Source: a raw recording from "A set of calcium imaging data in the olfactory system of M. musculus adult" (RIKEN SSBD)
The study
Two-photon GCaMP imaging in living adult mice at successive stages of the olfactory system (sensory neurons, their axon terminals in glomeruli, mitral/tufted cells), comparing activity during nasal airflow and during odors at several dilutions.

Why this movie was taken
It is one trial of a concentration series that includes 'Hex' and butyric acid at several dilutions and a no-odor blank. Here the odor is 'Hex' (hexanoic acid or hexanal; the label is ambiguous) at 1:100. The mouse is tracheotomized, with artificial sniffing, one cycle per 0.6 s (inferred). GCaMP3 reports calcium in olfactory bulb mitral/tufted cells, probably dendrites in glomeruli (inferred). Both panels show the same 509 x 24 µm strip, 0.66 µm per pixel. Top: fluorescence (gray). Bottom: dF/F against the mean of 48-53 s; black no change, red +30%, yellow +80%, white +150% or more, blue -25%, cyan -50%. The 207 frames, 0.106 s apart, cover 48.0-69.8 s of a 73 s recording. Each averages 3 scans, and the dF/F is blurred by 4 µm. Motion and bleaching are uncorrected. Stimulus times are not recorded; onset near 55 s is inferred from signal timing in sampled trials of the series, and offset is unknown.

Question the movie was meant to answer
Does fluorescence in the strip change around odor delivery, where, in which direction, with what time course, and is any change locked to the sniff cycle?

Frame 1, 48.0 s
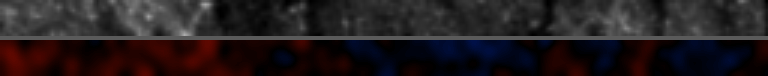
The strip runs through the mouse olfactory bulb, where mitral and tufted cells carry odor information out of the glomeruli to the cortex. Each glomerulus gathers axons from sensory neurons expressing one receptor type, and these release glutamate onto mitral/tufted dendritic tufts. Periglomerular and other local interneurons inhibit the same circuit, so an odor can excite some glomeruli and suppress others. GCaMP3 reports the resulting calcium in mitral/tufted cells, rising and falling more slowly than the spikes and synaptic input behind it. Because a pump draws air through the nose every 0.6 s, airflow itself may drive rhythmic input, since many sensory neurons also respond to mechanical pressure. The trial asks what Hex at 1:100 adds to that rhythm.

The cells are now at baseline, about 7 s before the inferred odor onset. Brighter patches of neuropil with fine processes, separated by dark gaps, are probably dendritic tufts of neighboring glomeruli, with the gaps being vessels or borders. Calcium signal sits slightly above its baseline mean in the brightest patch and slightly below it in the dimmer middle stretch. These weak differences could reflect sniff-phase activity, spontaneous firing, slight tissue motion or noise; one frame cannot separate them.

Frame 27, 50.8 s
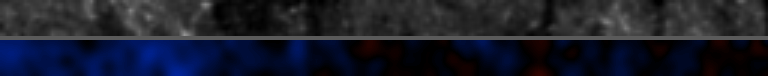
The mitral/tufted tufts are still at baseline, about 4 s before the inferred odor onset, but their calcium rises and falls with every artificial sniff. In the brightest patch it peaks near 48.1, 48.7, 49.3, 49.9 and 50.5 s, swinging about 8% either side of its mean, and 50.8 s falls in a trough. So the slight elevation at 48.0 s was one phase of a regular 0.6 s rhythm.

Airflow probably drives it: about half the sensory neurons of the main epithelium respond to mechanical stimulation [PMC4179545], though pump times are not recorded here. Glomeruli differ in strength and phase. The far patch swings almost as strongly but peaks roughly 0.06 s after the brightest patch, the brightest patch's outer neighbor peaks slightly before it, and the middle stretch hardly takes part, at about 1%. Sideways movement of the whole strip would not grade the signal this way, and the processes hold position to within a small fraction of a micrometer. Small movements in depth could still contribute.

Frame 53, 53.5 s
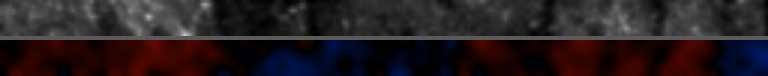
The mitral/tufted tufts keep their sniff rhythm, before the inferred odor onset, with no sustained response yet. Calcium in the brightest patch peaks near 51.1, 51.6, 52.2, 52.9 and 53.5 s and dips about 8-9% below its mean between peaks. Period and size match the preceding cycles, which strengthens the case for airflow-driven input.

The order among glomeruli also holds. The far patch and the territory on its inner side trail the brightest patch by about 0.06 s: at 53.6 s the brightest patch has already dropped back to its mean while the far patch is still about 6% above it. Sensory axon timing or local inhibition could set this lag; pump-linked tissue motion is less likely, because the middle stretch, lying between them, barely varies. The far patch's outer neighbor has a weak rhythm and has slipped to about 5-7% below its mean since 53.3 s, a small drift that precedes any odor.

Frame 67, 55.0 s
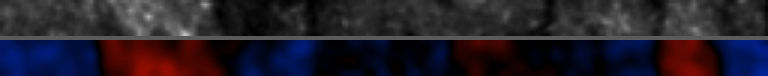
Two glomerular territories are starting to respond to the odor, and a third shows a hint. At 55.0 s, calcium signal in the mitral/tufted dendrites of the brightest patch and of a small far patch is about 10-12% above baseline, while the neuropil flanking each sits below it. Until 54.8 s these two kept the sniff rhythm, with lows near 53.8 and 54.4 s and highs near 54.1 and 54.7 s.

At this point of the cycle they should be about 5-8% below baseline, as in every earlier sniff and as the outer neighbor of the brightest patch still is. A patch bordering the middle stretch is about 3% above baseline where it is usually 3% below. Odor reaching sensory neurons with suitable receptors would add glutamate release in only their glomeruli, producing such sharp borders. The timing matches the inferred onset, and the break in phase makes an ordinary airflow swing unlikely, though the rise is still small. The far patch's outer neighbor has been several percent below baseline since about 53.4 s, so its low value is not yet evidence of odor-driven inhibition.

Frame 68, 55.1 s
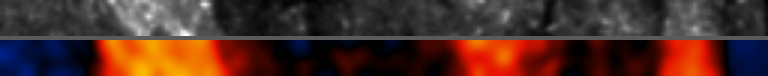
The mitral/tufted dendrites in three glomerular territories are now clearly responding, almost certainly to the odor. In about 0.1 s, their calcium signal climbs to roughly 55% above baseline in the brightest patch, 36% in the small far patch and 34% in the third patch, which borders the middle stretch. The territory between the third and far patches also edges up, to about 4%.

At this phase of earlier sniffs all four were about 3-7% below baseline, so a shifted airflow rhythm does not explain the rise. Sensory axons carrying Hex-sensitive receptors probably release a burst of glutamate onto these tufts. The clean-air blank trial of this series supports an odor cause: there the third and far patches do not rise at this time, and the brightest patch gains only about 20% somewhat later. Whole-strip motion is unlikely, because the processes hold position and the outer neighbors stay slightly below baseline. Those neighbors do not deepen, so there is no sign of added lateral inhibition yet.

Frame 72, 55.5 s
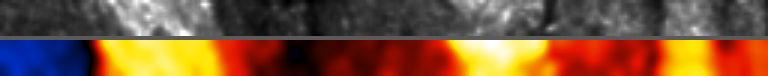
The odor response is building across several glomeruli, at different speeds. The mitral/tufted dendrites of the brightest patch rise fastest, reaching about 87% above baseline by 55.2 s and 100% at 55.3 s before leveling off near 93%. The third patch keeps climbing and overtakes them by 55.4 s, averaging about 110%, and 150% in places, by 55.5 s. The small far patch reaches about 75%, and the territory between the third and far patches joins more weakly, at about 27%. Receptor affinity, sensory axon timing and local inhibition could set these differences, and slow or saturating GCaMP3 may shape the plateau.

The outer neighbor of the far patch now responds too: it goes from below baseline to about 35-45% above it, starting roughly 0.1-0.2 s late, probably as a separate, slower input. The outer neighbor of the brightest patch recovers slightly at 55.2 s, then sinks to about 13% below by 55.5 s. Suppression by the odor could explain this, but the timing also fits the low sniff phase, so a lasting dip is needed to tell. The middle stretch rises only weakly, to about 14%.

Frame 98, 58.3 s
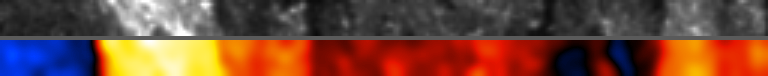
The odor response is now diverging: some glomeruli stay driven while others adapt. The third patch's mitral/tufted dendrites peak around 115% above baseline (150% in places) at 55.6-55.9 s, then fall steadily to about 28% by 58.3 s, and the territory beyond it fades from about 27% to near baseline. The brightest patch averages 100-115% per sniff, and the far patch eases from about 80% to 55-65%. Odor removal would not explain so selective a decline. Elsewhere, strong odor makes glutamate input to some glomeruli adapt quickly while others hold [PMC8059884].

Sniff-timed input persists on top of the odor. The brightest patch and its inner neighbor, which has risen to about 50%, peak together at 55.8, 56.4, 57.0, 57.6 and 58.2 s. The far patch now peaks about 0.25 s after the brightest patch, not 0.06 s, so the odor has shifted its timing within the sniff.

The outer neighbor of the brightest patch stays about 20% below baseline, and its sniff swings shrink from about 7% to 2%. It has apparently lost its airflow-driven input. Lateral inhibition is possible, but elsewhere suppressed tufts nearly always show reduced glutamate input too [PMC8059884].

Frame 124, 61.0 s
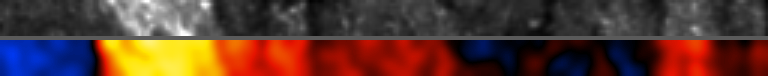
The glomeruli are now separating into driven, fading and silenced groups. The third patch's mitral/tufted dendrites finish their decline, from about 28% above baseline at 58.3 s to about 4% by 59.6 s, and sit at or slightly below baseline by 61.0 s; the territory between it and the far patch is near baseline too. The far patch fades more slowly, from about 56% to 34% per sniff, and its outer neighbor from about 40% to 11%. The brightest patch still averages 85-100%, too sustained for one decaying GCaMP3 transient, so its drive continues. Adaptation local to each glomerulus's input remains the simplest account.

The brightest patch, its inner neighbor and the middle stretch pulse with each sniff, with peaks at 58.8, 59.4, 60.0 and 60.6 s. The brightest patch peaks just under 0.1 s earlier in the cycle than before odor, whereas the far patch peaks about 0.1 s later, when the brightest patch is near its trough. One timing error cannot shift two glomeruli in opposite directions, so the odor probably retimes their inputs or inhibition.

The outer neighbor of the brightest patch stays about 16-20% below baseline, its rhythm still nearly flat, consistent with lost airflow drive.

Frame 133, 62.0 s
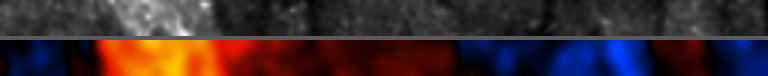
The odor drive is probably ending. From about 61.2 s the excited mitral/tufted dendrites drop together: the brightest patch falls from about 95% above baseline to 54%, the far patch from about 35% to near 6%, and the inner neighbor and middle stretch also fall. Meanwhile the suppressed outer neighbor of the brightest patch recovers from about 17% below baseline to near it by 61.8 s. These opposite changes argue against bleaching and fit removal of the odor. In other trials of this series, with other dilutions or butyric acid, strongly driven glomeruli also start to collapse around this time, which favors the end of delivery over adaptation.

The brightest patch does not simply decay. It peaks at 61.1 s, dips at 61.5 s, rebounds to about 76% at 61.8 s and falls again at 62.0 s, so sniff-linked input persists and part of the first drop is sniff phase.

The territory between the third and far patches sinks to about 15% below baseline, and the far patch's outer neighbor to about 10% below; the third patch itself is only about 5% below. Inhibition outlasting excitation, or reduced airflow-driven input, could explain this undershoot.

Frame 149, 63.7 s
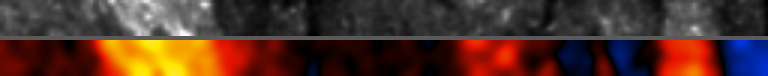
The mitral/tufted output has settled into sniff-timed bursts at a lower level. The brightest patch peaks at about 67% above baseline at 62.4, 63.0 and 63.6 s with lows near 33-37%, so its mean has halved from the odor period and then held. The far patch falls to baseline at 62.1-62.3 s, then peaks at about 25, 32 and 38% at 62.5, 63.1 and 63.7 s. Its lag behind the brightest patch shrinks back to about 0.1 s, so the odor's shift in timing is largely reversed.

The bursts are larger than before odor, about 17% either side of the mean instead of 8% in the brightest patch. Lingering odor, or airflow responses enhanced after it, could produce this. Motion alone fits poorly, because the far patch's outer neighbor stays about 15-20% below baseline with little rhythm.

Recovery is uneven. The brightest patch's outer neighbor again swings around baseline with each sniff. The third patch, silent through 62.9 s, reaches about 5% at 63.1 s and 22% (40% in places) at 63.7 s. The territory between it and the far patch stays suppressed, about 10% below baseline on average.

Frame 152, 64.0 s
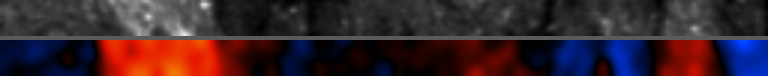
The mitral/tufted tufts are between bursts: the input that peaked at 63.7 s has largely ended, and calcium is being cleared until the next sniff. The brightest patch drops from about 68% above baseline to 40% by 63.9 s and then almost levels off at 36%. The far patch holds at about 38% through 63.8 s and then falls to about 18% at 64.0 s. This low comes about 0.6 s after the previous trough, adding another cycle of locking, and the far patch again lags by roughly 0.1 s.

The third patch falls from about 22% to 8%. Much of its rise was therefore this burst, but its trough now stays above baseline, where the one before was just below it, so sniff by sniff it is recovering. The territory beyond it slips back to about 10% below baseline, and the brightest patch's outer neighbor just below baseline, as at earlier low phases. The brightest patch remains elevated even in its trough, from lingering odor drive or calcium not yet cleared. The far patch's outer neighbor stays about 18% below baseline, so its suppression outlasts this cycle.

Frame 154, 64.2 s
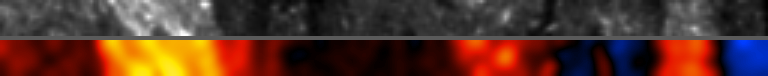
The next sniff-timed burst has begun, and it recruits glomeruli in the same order as before. Calcium in the mitral/tufted dendrites of the brightest patch jumps from about 36% above baseline to 56% by 64.1 s and 69% (85% in places) by 64.2 s, while its outer neighbor crosses from just below baseline to about 12% above it. The far patch stays near 20% through 64.1 s and only then climbs to about 37%. The third patch also makes most of its rise late, reaching about 29% (50% in places), more than in the last burst.

This upswing comes roughly 0.5-0.6 s after the 63.7 s burst, adding another cycle of locking. The repeated lag of just under 0.1 s probably reflects when each glomerulus's sensory axons are driven, or how strongly local inhibition delays its tuft.

Suppression eases to near baseline in the territory between the third and far patches, but the far patch's outer neighbor stays about 18% below. That uneven response argues against whole-strip motion and suggests inhibition or lost input still holds that glomerulus down.

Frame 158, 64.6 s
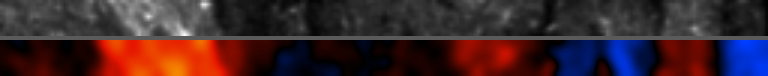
The sniff-timed burst has ended, and glomeruli shut off in the order they switched on. Calcium in the mitral/tufted dendrites of the brightest patch falls from about 69% above baseline at 64.2 s to 35% at 64.5 s, then edges up to 40% by 64.6 s. The far patch peaks near 39% at 64.3 s, drops to about 21% at 64.5 s and reaches 13% at 64.6 s, roughly 0.6 s after its last low, so locking persists.

The third patch moves the other way from sniff to sniff: it peaked at about 36% at 64.3 s and its trough is now 16%, twice the previous one, so its input is still growing back. The far patch's trough is slightly lower than its last.

The territory between them sinks back to about 10% below baseline (20% in places), so its easing at 64.2 s was just the high sniff phase. The brightest patch's outer neighbor dips as well, while the middle stretch hardly changes. A fall that spares the middle stretch fits loss of excitation in each glomerulus better than motion of the whole strip.

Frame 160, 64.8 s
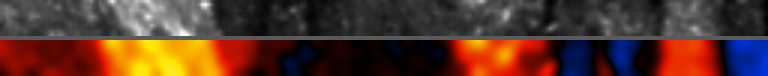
The next sniff-timed burst is driving the tufts, about 0.6 s after the last. Calcium in the brightest patch's mitral/tufted dendrites climbs from about 40% above baseline to 61% at 64.7 s and 70% (85% in places) at 64.8 s. The far patch rises from about 13% to 23% and then 36%. The brightest patch was already edging up at 64.6 s while the far patch was still falling, so the lag of roughly 0.1 s persists.

The far patch nearly regains its previous peak from a slightly lower trough, so its burst input is not weakening. The third patch reaches about 40% (70% in places), more than in the last two bursts, and the brightest patch's outer neighbor rises to roughly 15%. Both probably regain airflow-driven input as suppression or adaptation lifts, and lingering odor could add to the third patch.

The territory between the third and far patches eases only to about 4% below baseline, and the far patch's outer neighbor stays about 16-19% below.

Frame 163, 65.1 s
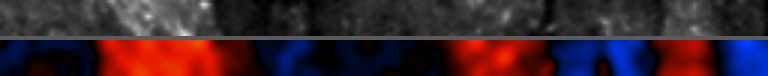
The tufts are shutting off again after the 64.8 s burst, in the same order as before. Calcium in the brightest patch's mitral/tufted dendrites falls steadily, from about 70% above baseline to 58%, 43% and then 31% at 65.1 s. The far patch edges up to about 40% at 64.9 s before dropping to roughly 18%, and the third patch also peaks at 64.9 s, at about 42%, then falls to 22%. The lag of roughly 0.1 s therefore persists.

The brightest patch's burst peaks have stayed near 67-70% since 62.4 s, and its lows have stayed between 31 and 37%. Its drive is steady, with no sign that either the sniff-timed or the tonic part is fading. A tonic component this stable is more than leftover calcium from the odor period, so lingering odor or raised ongoing input probably maintains it.

The brightest patch's outer neighbor swings from about 15% above baseline to just below it, and the territory between the third and far patches deepens to about 11% below. Both fit lost excitation at the low sniff phase. The far patch's outer neighbor stays suppressed.

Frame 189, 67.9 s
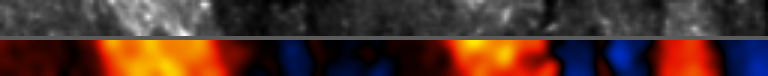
The mitral/tufted tufts keep firing in sniff-timed bursts. Calcium in the brightest patch peaks at about 59-66% above baseline at 65.4, 66.0, 66.6, 67.2 and 67.8 s, with lows of 29-32% between. The far patch peaks at about 30-34%, roughly 0.1 s later each time, and falls to 8-15%. Both are nearly steady, so this activity is maintained rather than decaying.

The third patch strengthens a little more, its peaks rising from about 45 to 49% and its lows from 18 to about 24%. Recovery from adaptation or waning inhibition probably restores its input, though lingering odor could contribute. These bursts, about 12% either side of its mean, far exceed its pre-odor rhythm of about 3%, so it is doing more than returning to its earlier airflow response.

The territory between the third and far patches stays suppressed, moving between about 4 and 14% below baseline with each sniff. The far patch's outer neighbor eases from about 20% to 11% below, a slow release. The brightest patch's outer neighbor swings around baseline, as it did before odor.

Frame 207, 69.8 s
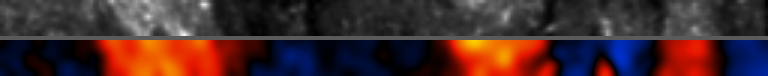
The mitral/tufted tufts remain locked to the sniff rhythm to the end, with little lasting change in the main territories. Calcium in the brightest patch peaks at about 64-65% above baseline at 68.4, 69.1 and 69.6 s with lows of 29-32%. The far patch peaks at about 31-32% roughly 0.1 s later and falls to 8-11%. The third patch follows with the far patch, at 50% in bursts and 25% between, so its recovery has leveled off.

The territory between the third and far patches stays about 4-15% below baseline, deepest at low phases, and the far patch's outer neighbor about 10-16% below. One fine process in the former brightens in its lower part from about 69.4 s and stays up for the last half second, while the tissue around it keeps its rhythm, perhaps a single dendrite escaping suppression, though slight depth motion could do this.

In the blank trial the tufts show only a modest airflow rhythm at this time, about 7% in the brightest patch and 2% in the third, so bursts this large are an aftereffect of the odor period. Residual odor drive and odor-altered airflow responses remain inseparable here.

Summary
In the olfactory bulb, sensory axons excite mitral/tufted dendrites within each glomerulus, while local interneurons inhibit them; GCaMP3 reports the resulting calcium. From 48.0 to 54.9 s the tufts followed a regular 0.6 s rhythm, about 8% either side of the mean in the brightest patch and almost absent in the middle stretch, consistent with airflow-driven input. At 55.0-55.1 s three territories began responding, almost certainly to Hex. The brightest patch stayed near 85-115% above baseline per sniff until about 61 s. The third patch peaked near 115% (150% in places) at 55.6-55.9 s and was almost at baseline by 59.6 s, while the far patch faded more slowly. The territory between these two rose only to about 27%, then sank below baseline from about 61 s. The brightest patch's outer neighbor was held about 20% down until 61.8 s, its sniff rhythm nearly abolished. Around 61-62 s the drive fell, probably as odor ended. From 62.4 s enlarged sniff-timed bursts continued to 69.8 s in the brightest and far patches, and the third patch joined from about 63.1 s. All percentages are underestimates, since detector offset was not subtracted.

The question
The movie answers most of the question. Fluorescence changes at the inferred odor onset, upward in several territories and downward in the brightest patch's outer neighbor. Time courses are sustained (brightest patch), transient then recovering (third patch), slowly fading (far patch) or excitation followed by lasting suppression (far patch's outer neighbor). A 0.6 s rhythm is visible in consecutive cycles before, during and after odor. In the blank trial the rhythm is present, the third and far patches and both outer neighbors show no comparable response, and the brightest patch rises only about 20%, so most of the response is due to Hex. Other odor trials also collapse around 61-62 s, which supports an offset near 61 s. Without pump and valve records, locking to the pump itself is inferred. Sideways motion is negligible, but depth motion cannot be excluded.

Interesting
1. The far patch normally trails the brightest patch by about 0.06 s; during odor it trails by about 0.25 s, and afterwards by 0.08 s. The brightest patch moves earlier while the far patch moves later, so odor appears to retime glomeruli within the sniff. The shift is consistent across cycles in this trial; its origin, in axon timing or inhibition, is open. Faster scanning of axons and tufts with recorded pump pressure would test it.

2. After odor, bursts exceed the earlier airflow rhythm: about 17% against 8% either side of the mean in the brightest patch and 12% against 3% in the third, whose late signal grew with Hex strength in the three trials compared. Residual odor arriving with each sniff, or enhanced airflow responses, could explain this. Axon imaging after a measured offset would help.

3. The brightest patch's outer neighbor loses both tone and rhythm during Hex, yet is strongly excited in the butyric acid trial, so it is a working glomerulus with other tuning. Lateral inhibition is possible, but elsewhere suppressed tufts nearly always show reduced glutamate input [PMC8059884]. Imaging glutamate there, with local GABA receptor block, would separate these.

